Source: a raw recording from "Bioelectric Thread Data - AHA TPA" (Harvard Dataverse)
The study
The authors seed fibrin threads with human iPSC-derived cardiomyocytes (WTC-GCaMP6f line), intending them to carry excitation between pieces of heart tissue. The protocol describes Matrigel-coated threads and 5% human cardiac fibroblasts.

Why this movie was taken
It is one of several microscope videos of threads in culture, in brightfield or calcium fluorescence, with purified or unpurified cardiomyocytes on different days. This one is purified cells, day 7 after seeding, with no stimulation recorded. Top: green channel (GCaMP6f) in grey; brighter means more calcium or more cells. Bottom: same field as smoothed dF/F against each pixel's 10th percentile, damped in dim areas and only qualitative. The consumer camera is non-linear and motion is not corrected, so movement can mimic signal, and whole-field shifts may be stage or camera shake. The whole recording is shown: 259 frames, 33.4 ms apart, 0-8.61 s, shrunk from 1920x1080, fixed contrast, gamma 0.7. Scale unknown; magnification differs between movies. Use of a contraction blocker is not recorded.

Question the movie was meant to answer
Does calcium fluorescence along the thread change over time without recorded stimulation, and if so where, when and how regularly?

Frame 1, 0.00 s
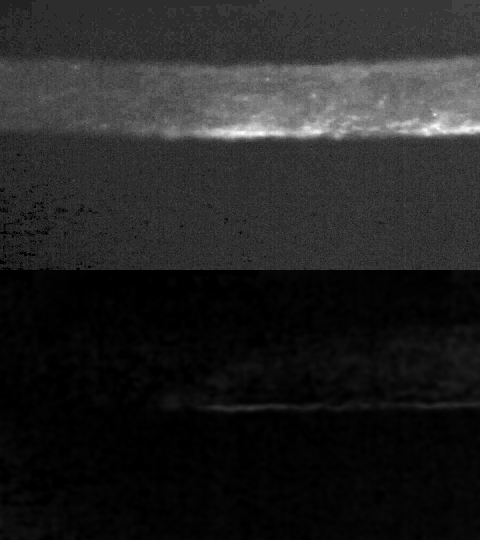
The thread is a fibrin scaffold seeded a week ago with purified human iPSC-derived cardiomyocytes, perhaps alongside cardiac fibroblasts, which the protocol mentions but which cannot be told apart here. In such cardiomyocytes, an action potential opens L-type calcium channels, and the entering calcium triggers more release from the sarcoplasmic reticulum through ryanodine receptors. Calcium then drives contraction until SERCA and the sodium-calcium exchanger clear it. GCaMP6f reports each rise, smoothed by its own kinetics. Immature iPSC-cardiomyocytes often pace themselves, and gap junctions can spread one cell's beat to its neighbours. The movie asks whether cells on this thread fire unprompted, how regularly, and whether they fire together.

At this moment most of the thread sits near its calcium baseline, with dF/F close to zero apart from a faint rise in the brighter half. GCaMP6f is strongest along one margin of that half, which probably means more cells, or cells in better focus, there; higher resting calcium is also possible. The thin dF/F line hugging this margin is suspect, because a small sideways shift of so bright an edge would produce it. One frame cannot tell true quiescence from the gap between beats or the tail of a transient.

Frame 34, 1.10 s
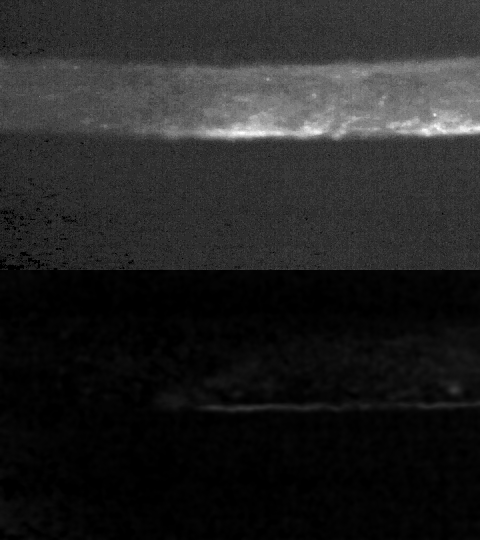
Most cells on the thread stay near their calcium baseline for this first 1.1 s, with no thread-wide transient and no wave travelling along it. That makes the tail of a beat an unlikely explanation for the quiet start, although a long gap between beats remains possible.

One spot does brighten. A patch about a fifth of the thread's width across, just inside the bright margin near the brighter end, rises by roughly 20-30% between about 0.5 and 0.7 s, then holds a plateau to 1.10 s. Its neighbours do not change and the thread keeps still, so movement explains it poorly; heavy video compression in the first half second leaves its exact start uncertain. This is probably calcium rising in one cell or a small cluster without recruiting its neighbours, as weak local coupling or a subthreshold store release would allow.

The thin line along the margin holds nearly constant, whereas a beat's calcium would rise and fall. This strengthens the suspicion that it reflects a position offset from the baseline rather than firing.

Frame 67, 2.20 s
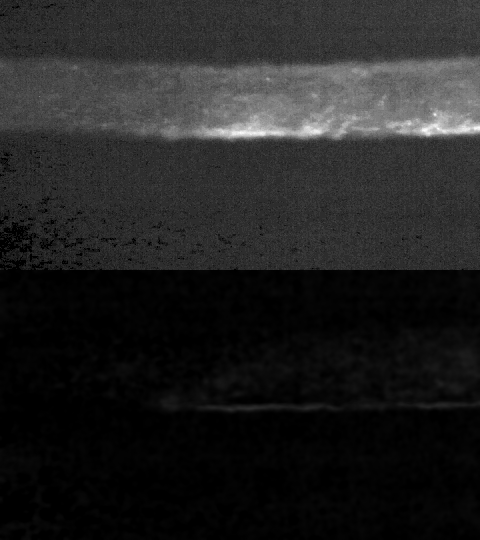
The small patch just inside the bright margin returns to baseline. Its fluorescence holds its plateau until about 1.3 s, has lost half its rise by about 1.75 s and is back at rest by about 2.0 s, giving an episode of roughly 1.5 s from its appearance near 0.5 s. A quick rise, a plateau and a slower fall fit one calcium transient in a cell or small cluster, with SERCA and sodium-calcium exchange probably clearing the calcium and GCaMP6f stretching the tail. The adjacent tissue and margin line barely change as the patch fades, which argues against a twitch or shift of the thread; a focus change confined to one cell is hard to exclude but unlikely.

No neighbouring region visibly follows, and the rest of the thread stays near baseline. The event therefore did not propagate, perhaps because coupling there is weak or because it was a local store release rather than an action potential. One episode says nothing yet about regularity.

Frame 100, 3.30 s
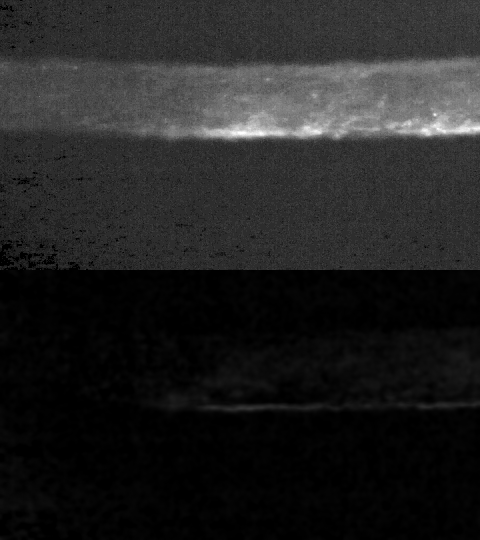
The cells stay near their calcium baseline from 2.20 to 3.30 s. No transient appears anywhere on the thread, and the small patch inside the bright margin does not fire again. If its earlier rise was a beat, the next is already more than about 2.8 s after the first began. Other iPSC-cardiomyocytes on fibrin microthreads beat at about 0.8 per second at day 7 (PMC6004416), so this thread is either pacing very slowly, mostly quiescent, or producing transients too small to detect here. Cooling on the microscope stage slows such cells (PMC10098744), but temperature is not recorded.

The margin line and the faint haze over the brighter half persist almost unchanged. Holding steady for over 3 s is far too long for an ordinary cardiomyocyte transient. Because dF/F is measured against each pixel's low values across the recording, these regions must be dimmer at some other time. A small thread shift would do that at the margin; for the haze, slow drift, bleaching or a later change in resting calcium all remain open.

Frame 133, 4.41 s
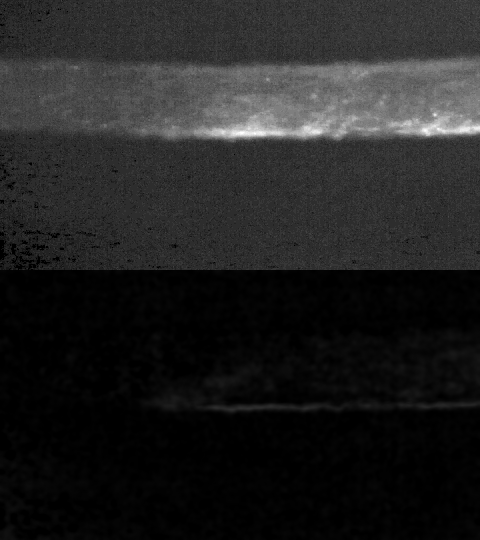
The thread stays quiet for another 1.1 s. No transient rises and falls along it, and the small patch inside the bright margin still has not fired again, about 3.9 s after its first rise began. The haze near the dimmer end of the bright margin looks slightly patchier by 4.20-4.41 s, but the change is barely above flicker and does not spread, so I would not call it calcium release.

If these cells are truly at rest, their pacemaker currents are probably too weak to bring them to threshold, or non-firing neighbours are electrically loading any cell that tries to fire. Quiescence would not make them inexcitable: a thread meant to relay excitation could wait silently for input, which only stimulation would test.

The margin line persists and fills in slightly along its fainter stretch, with no beat-like rise and fall, so a small positional offset still explains it better than firing.

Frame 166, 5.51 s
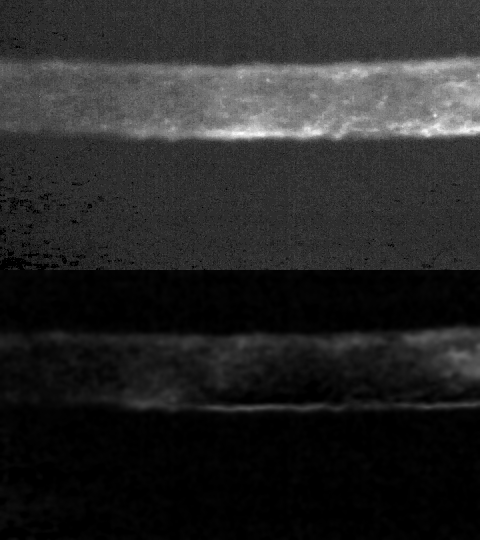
Cardiomyocytes along the whole visible thread now raise calcium, the first thread-wide transient of the recording, and they do so in sequence from the bright end. Cells at the bright end leave baseline at about 5.41-5.44 s, mid-thread follows near 5.46 s, and GCaMP6f at the dim end is rising by about 5.49 s. That lag of roughly 65 ms is ordered along the thread, as expected of an action potential spreading between cells, probably through gap junctions, opening L-type channels and triggering store release as it passes. The stepwise order explains the rise better than a shift or lamp flicker would.

Because the earliest rise lies at the end of the field, excitation either began there or entered from beyond it; the pacemaker itself is not identified. The rise is strongest inside the bright end and along the margin opposite the bright one. Tissue just inside the bright margin responds least, in raw fluorescence as well as dF/F, through weaker firing, camera compression of bright signals or slight displacement.

The thread can conduct as a unit, after more than 5 s without doing so.

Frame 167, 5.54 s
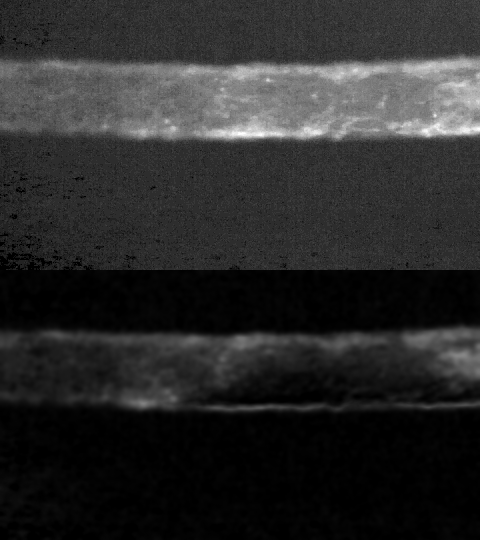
Calcium is still climbing along the whole thread 33 ms later, so this is the upstroke of the transient rather than its peak. dF/F rises further at both ends, most clearly at the margin patch just beyond where the bright margin begins, in nearby cells and along the opposite margin. Store release through ryanodine receptors is probably still adding calcium, while GCaMP6f needs tens of milliseconds to report it.

The bright end, which led the onset, is well ahead, and the dimmer half is now gaining just as much per frame. This fits excitation that has already swept from the bright end to the dim end, leaving all regions in their upstroke at once with the dim end furthest behind.

Just inside the bright margin, calcium also rises, but far less than elsewhere. These cells are therefore probably not silent; why their signal is small remains open.

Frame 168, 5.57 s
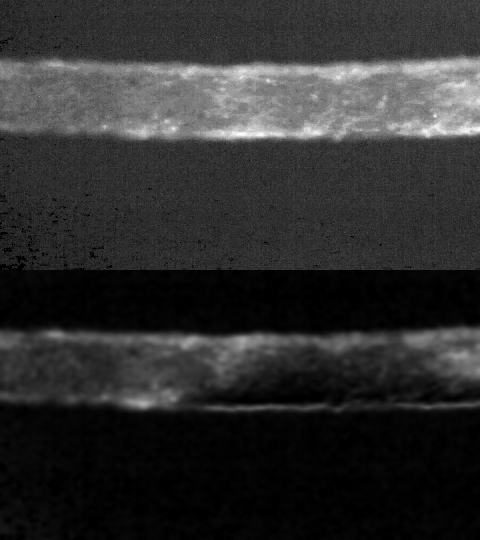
Calcium is still rising along the whole thread about 150 ms after the bright end first fired. At the bright end the rise is slowing, each frame now adding about half of what the one before added, while the dimmer half is still climbing at close to full rate. dF/F gains strongly along the margin opposite the bright one, in the patch just beyond where the bright margin begins, and in cells near mid-thread. The bright end's upstroke is therefore nearing its peak as store release slows and SERCA begins to match it.

The dim end's lag has two possible parts: it was excited later, and its cells may also release calcium more slowly. GCaMP6f's own rise blurs both. Some of the newly crisp spots may reflect frame-to-frame compression rather than individual cells firing.

Tissue just inside the bright margin remains lowest but keeps rising too. The bright half of the thread has moved toward its own margin by only about 1-2% of the thread's width, so any contraction so far is small.

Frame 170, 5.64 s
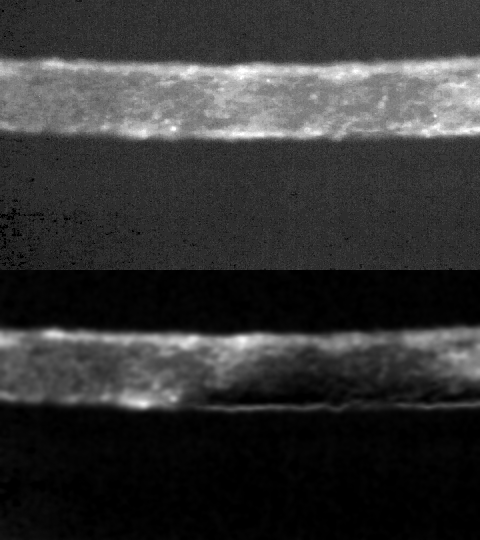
Calcium keeps climbing in the dimmer half of the thread, about 200 ms after the bright end first fired, while cells at the bright end still gain but more slowly. GCaMP6f rises step by step along the margin opposite the bright one, in the patch just beyond where the bright margin begins, and through the interior. At the bright end the gain shrinks with each frame, so release there is probably close to being balanced by SERCA and sodium-calcium exchange.

The ordered onset already showed excitation arriving from the bright end; the gap that is now opening is wider than that delay alone would predict if all cells had the same kinetics. A long rise is common in immature iPSC-cardiomyocytes, where sparse T-tubules leave calcium to spread inward from the membrane (PMC10060306), and GCaMP6f lengthens it further.

Tissue inside the bright margin, and the margin with it, brightens modestly and stays the weakest part of the response. The bright half has moved about 2% of the thread's width toward its own margin since the beat began, which may be the first sign of contraction.

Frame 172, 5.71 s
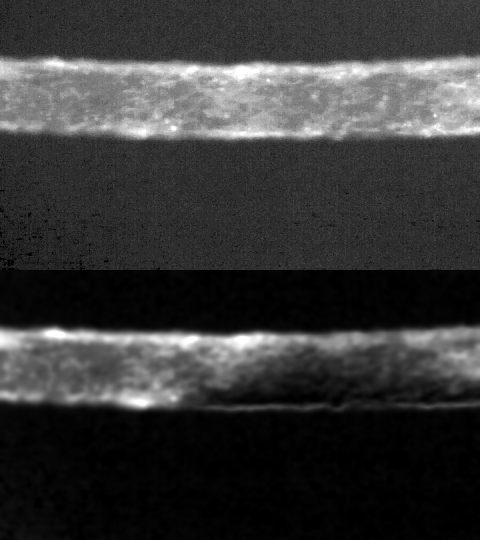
Cells in the dimmer half of the thread are still gaining calcium, while those at the bright end have flattened onto their peak about 300 ms after they first fired. GCaMP6f strengthens again at the dim end, along the margin opposite the bright one and in the patch just beyond where the bright margin begins. At the bright end the interior no longer changes appreciably, so SERCA and sodium-calcium exchange probably now match release there.

The dim end started only about 65 ms later, yet it is still well short of levelling off. Later arrival of excitation therefore explains part of the lag, and slower calcium kinetics in the dimmer half probably explain the rest. The camera's non-linearity could exaggerate the bright end's plateau.

Tissue inside the bright margin gains a little more and stays lowest. The bright half holds its small displacement toward its own margin, about 2% of the thread's width, so any contraction remains slight.

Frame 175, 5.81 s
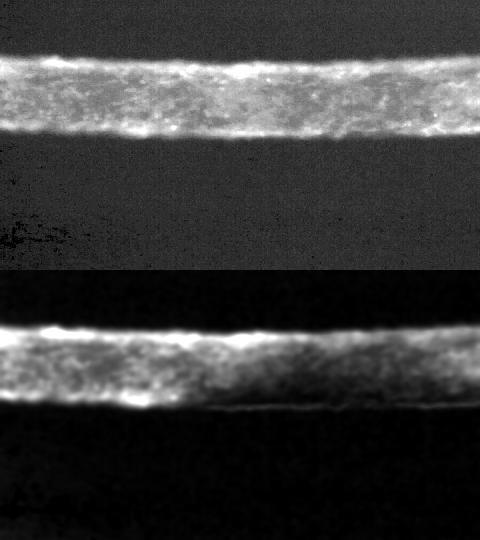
Calcium is still rising in the dimmer half of the thread, whereas cells at the bright end peak near 5.77 s and have just begun to fall. GCaMP6f strengthens through the dim interior and along both of its margins, so calcium entry and store release there probably still outweigh SERCA and sodium-calcium exchange. With an onset delay of only about 65 ms, this prolonged climb again points to slower calcium kinetics in the dimmer half on top of the conduction delay, although GCaMP6f's own lag contributes.

The thread now moves toward the margin opposite the bright one, and the thin line beside the bright margin fades as it does so. That supports reading the line as a position offset rather than firing. The movement is uneven: the bright half is only undoing its small early deflection, while the dim end has already passed its resting position. Bending of this kind suits calcium-driven contraction pulling the thread better than a shake of the stage, which would move it all equally. The shift exaggerates the rise along the opposite margin, so the interior and near-margin gains are safer evidence.

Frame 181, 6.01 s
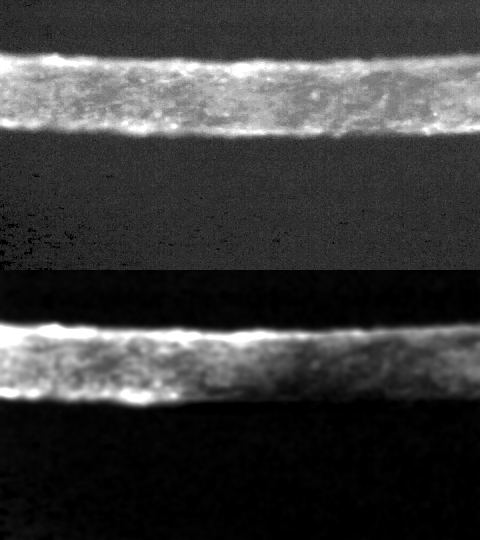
Calcium in the dimmer half of the thread is approaching its peak about 0.5 s after onset there, while cells at the bright end are now clearing theirs. GCaMP6f in the dim interior gains only slightly and is nearly level, so SERCA and sodium-calcium exchange there are probably close to balancing calcium entry and store release. At the bright end, dF/F weakens further, consistent with an earlier peak and faster kinetics, though displacement contributes to the contrast.

The thread keeps sliding toward the margin opposite the bright one, and the thin line beside the bright margin disappears by 6.01 s. This confirms that the line depended on position and was not firing. A gradual movement after the calcium rise fits calcium binding troponin and cardiomyocytes pulling on the fibrin. The dim end has moved about 5% of the thread's width from rest and the bright half only about 1%, so the thread is bending rather than shifting as a block; stage drift alone would not do that. No clear shortening along the thread is seen. Brightening along the opposite margin is partly motion.

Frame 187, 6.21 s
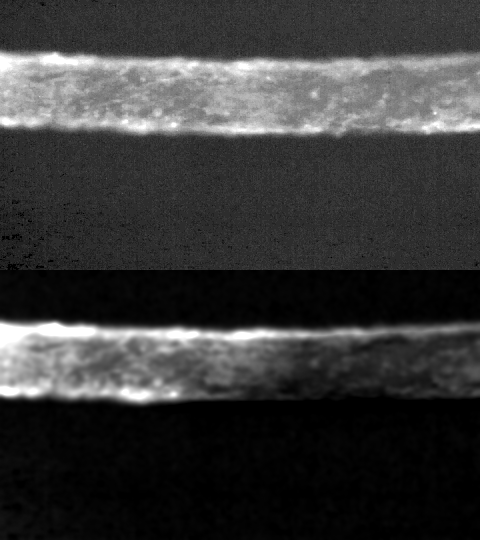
Calcium is now being cleared along most of the thread, faster in cells at the bright end than in the initially dimmer half. About 0.7 s after onset, GCaMP6f dF/F has fallen clearly and steadily through the bright-end interior, while the dimmer half has turned from its peak into a slow, slight decline. SERCA and sodium-calcium exchange probably outpace calcium entry and store release in both regions now, with slower removal in the dimmer half. The same cells that peaked later also decay later, and by more than the delay in their excitation, which again suits regional differences in calcium handling, though indicator kinetics and the non-linear camera stretch the tail.

The thread continues to move toward the margin opposite the bright one at a steady rate, now about 3% of its width from rest in the bright half and more at the dim end, with no relaxation yet. Continued movement while calcium falls fits force lagging calcium in cardiomyocytes. Brightness along that margin stays a poor guide to calcium, so I rely on the interior.

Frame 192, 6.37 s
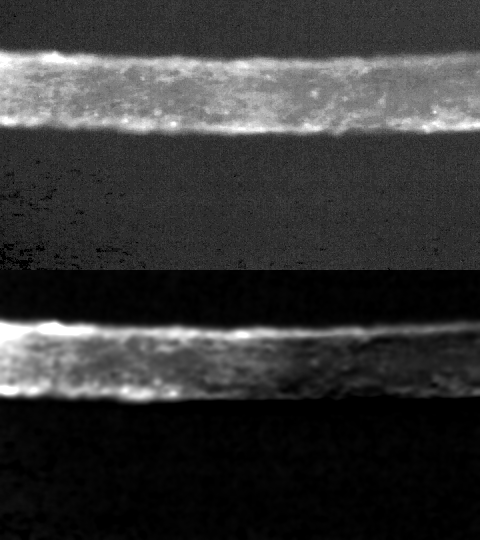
Cardiomyocytes in the initially dimmer half of the thread are now clearly clearing calcium too, about 0.9 s after onset. Their interior GCaMP6f dF/F falls smoothly from frame to frame, a more definite decline than the slight one I noted at 6.21 s. The bright-end interior, already well down, fades further toward baseline, so the remaining calcium is graded along the thread, highest at the initially dim end. SERCA and sodium-calcium exchange probably outpace entry and release throughout, with the later-peaking cells simply further behind. GCaMP6f's slow unbinding lengthens the tail, and the larger dF/F at the dim end partly reflects its lower resting fluorescence.

The thread is still moving toward the margin opposite the bright one at much the same rate, reaching nearly 5% of its width from rest in the bright half. If this is contraction, the cells are still building or holding force while their calcium falls, with relaxation yet to come. Fading along the opposite margin therefore still mixes calcium loss with movement.

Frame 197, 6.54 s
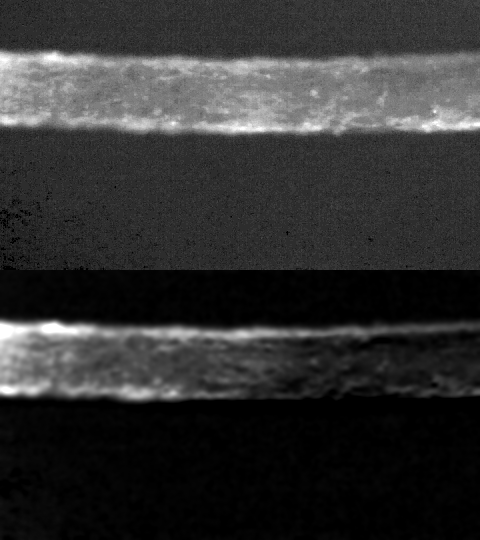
Cells in the initially dimmer half of the thread keep clearing calcium about 1 s after onset. Their interior GCaMP6f dF/F falls smoothly frame by frame, and so does the strong signal along the margin opposite the bright one. The bright-end interior changes less because it is already close to its pre-beat level. Calcium removal by SERCA and sodium-calcium exchange probably continues to exceed any remaining entry or release, and no cells re-fire on the tail.

The thread's movement toward the opposite margin slows and reaches its furthest point by about 6.54 s, some 6% of the thread's width from rest in the bright half and more at the dim end. If the movement is contraction, peak displacement comes about 0.8 s after the bright end's calcium peak and 0.4-0.5 s after the dim end's. Slow cross-bridge detachment and viscoelastic fibrin could produce such a lag, and the late-peaking dim half may be what prolongs the pull.

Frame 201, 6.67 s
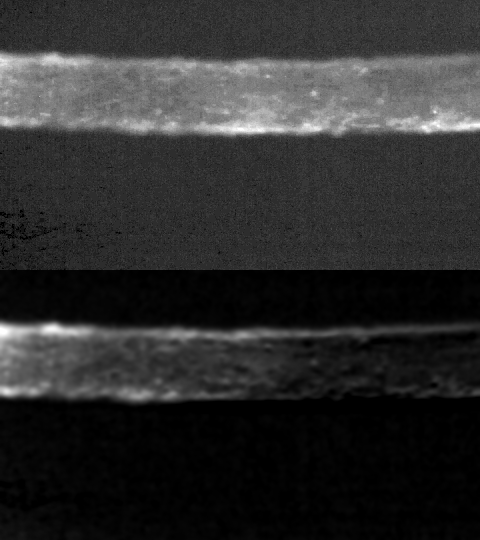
Cardiomyocytes in the initially dimmer half of the thread are still clearing calcium about 1.2 s after onset, and the last of it is concentrated toward the far dim end. GCaMP6f dF/F falls steadily there in the interior, along the margin opposite the bright one, and in the patch just beyond where the bright margin begins. The unprocessed fluorescence at that end dims too, so the fall does not depend on the dF/F calculation. The bright-end interior is back at its pre-beat level. SERCA and sodium-calcium exchange are probably still doing the removal.

This decline is slow even allowing for GCaMP6f's unbinding, which would suit immature cells with limited SERCA or a cool stage; neither was measured. The thread has also turned round: bright spots inside it are moving back toward the bright margin and have recovered nearly a fifth of their displacement. A reversal while calcium is still falling fits troponin losing calcium and cross-bridges beginning to detach.

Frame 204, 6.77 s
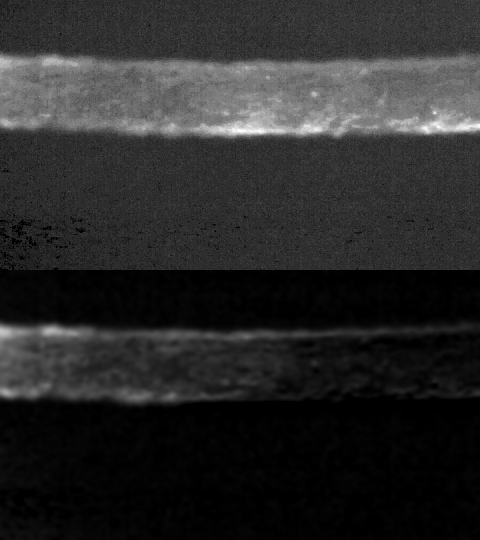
Cardiomyocytes in the initially dimmer half of the thread keep clearing calcium about 1.3 s after onset, and the thread is relaxing mechanically. GCaMP6f dF/F fades smoothly through the dim interior, with the remainder still highest at the far dim end. The bright-end interior has reached, and begins to slip just below, its pre-beat level, and no cells re-fire. SERCA and sodium-calcium exchange probably still outpace any remaining calcium entry or leak.

Both margins and the bright spots inside the thread continue back toward the bright margin, with about 40% of the displacement now recovered. The faint strip along the opposite margin weakens even at the bright end, as expected if that edge is withdrawing, so the margin's fading overstates calcium loss.

A reversal during calcium decline fits troponin releasing calcium, cross-bridges detaching and elastic fibrin recoiling. It follows the beat in time and was uneven along the thread, so stage shake is a poor alternative, although a contraction blocker would be needed to prove the cause.

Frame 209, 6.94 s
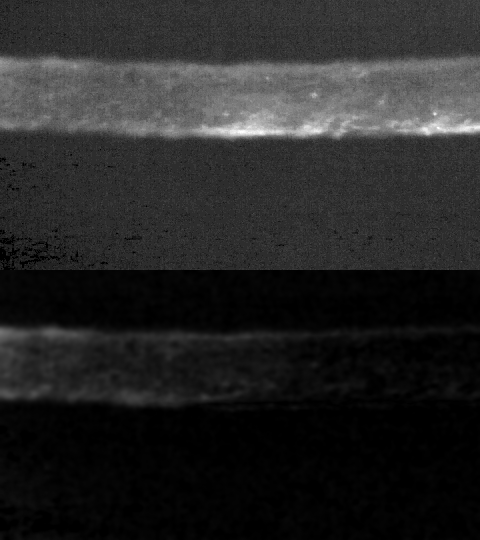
The thread is relaxing mechanically while its cardiomyocytes clear the last of their calcium, about 1.4 s after onset. Both margins and the bright spots inside keep moving back toward the bright margin, with about three quarters of the displacement recovered, and the thin dF/F line beside that margin reappears faintly by 6.91-6.94 s, so the edge is regaining its pre-beat position. A slide away after the calcium rise and a return during its fall fit cross-bridges engaging and then detaching, with stretched fibrin pulling the thread back. One out-and-back movement could in principle be coincidental stage shake, but one-way drift does not fit, and neither does a rigid shift, because the two ends moved by different amounts.

GCaMP6f dims smoothly through the initially dimmer interior, with the remainder still graded toward the far dim end, so SERCA and sodium-calcium exchange probably continue to outpace leak. The bright-end interior has now dropped about a tenth below its own pre-beat fluorescence, and nothing re-fires. Fading along the opposite margin mixes calcium loss with the edge's withdrawal.

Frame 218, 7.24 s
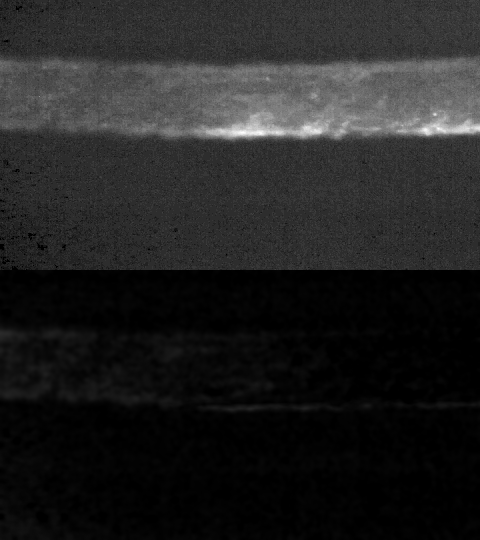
The cardiomyocytes have almost finished this calcium transient, about 1.7 s after it began, and the thread has largely recoiled. GCaMP6f dF/F in the initially dimmer half fades smoothly to a faint residue, still highest at the far dim end, so SERCA and sodium-calcium exchange are probably clearing the last calcium there, with the indicator's slow unbinding lengthening the tail. No cells re-fire.

The thin line beside the bright margin strengthens, while the strip along the opposite margin nearly vanishes. About a tenth of the displacement remains, as expected once cross-bridges have mostly detached and stretched fibrin is completing its recoil. Ending near the start makes a contraction-relaxation cycle the best reading, although one cycle without a contraction blocker cannot prove it.

The bright half now sits about 7-15% below its own pre-beat fluorescence, whereas the dim end does not undershoot, so the faint pre-beat haze there is gone. Bleaching would be gradual and did not produce such a step before the beat. Resting calcium may have been lowered by clearance after the beat, or the contraction may have left a slight change of focus.

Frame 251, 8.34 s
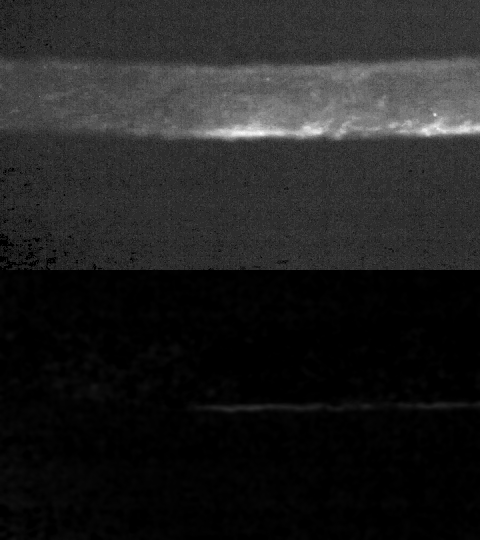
The cardiomyocytes finish the transient and return to rest. GCaMP6f dF/F at the far dim end falls markedly by 7.41 s, and by about 7.6-7.8 s only weak mottling remains, close to flicker. The visible signal thus lasted a little over 2 s in the slowest region, a long decay that would suit limited SERCA activity plus slow indicator unbinding.

No cells re-fire by 8.34 s, about 2.9 s after onset. With more than 5 s of quiet before it, this gives one thread-wide event and no measured beat interval, so regularity cannot be judged. A slow or intermittent pacemaker is likely, at or beyond the bright end where the beat appeared first.

The thin line beside the bright margin strengthens slightly, then holds, as the thread completes the last tenth of its recoil by about 7.4-7.6 s. Settling at its pre-beat position favours contraction and relaxation over drift, but only one cycle was seen. Fluorescence in the bright half stays about a tenth below its pre-beat level, so that change outlasts the movement.

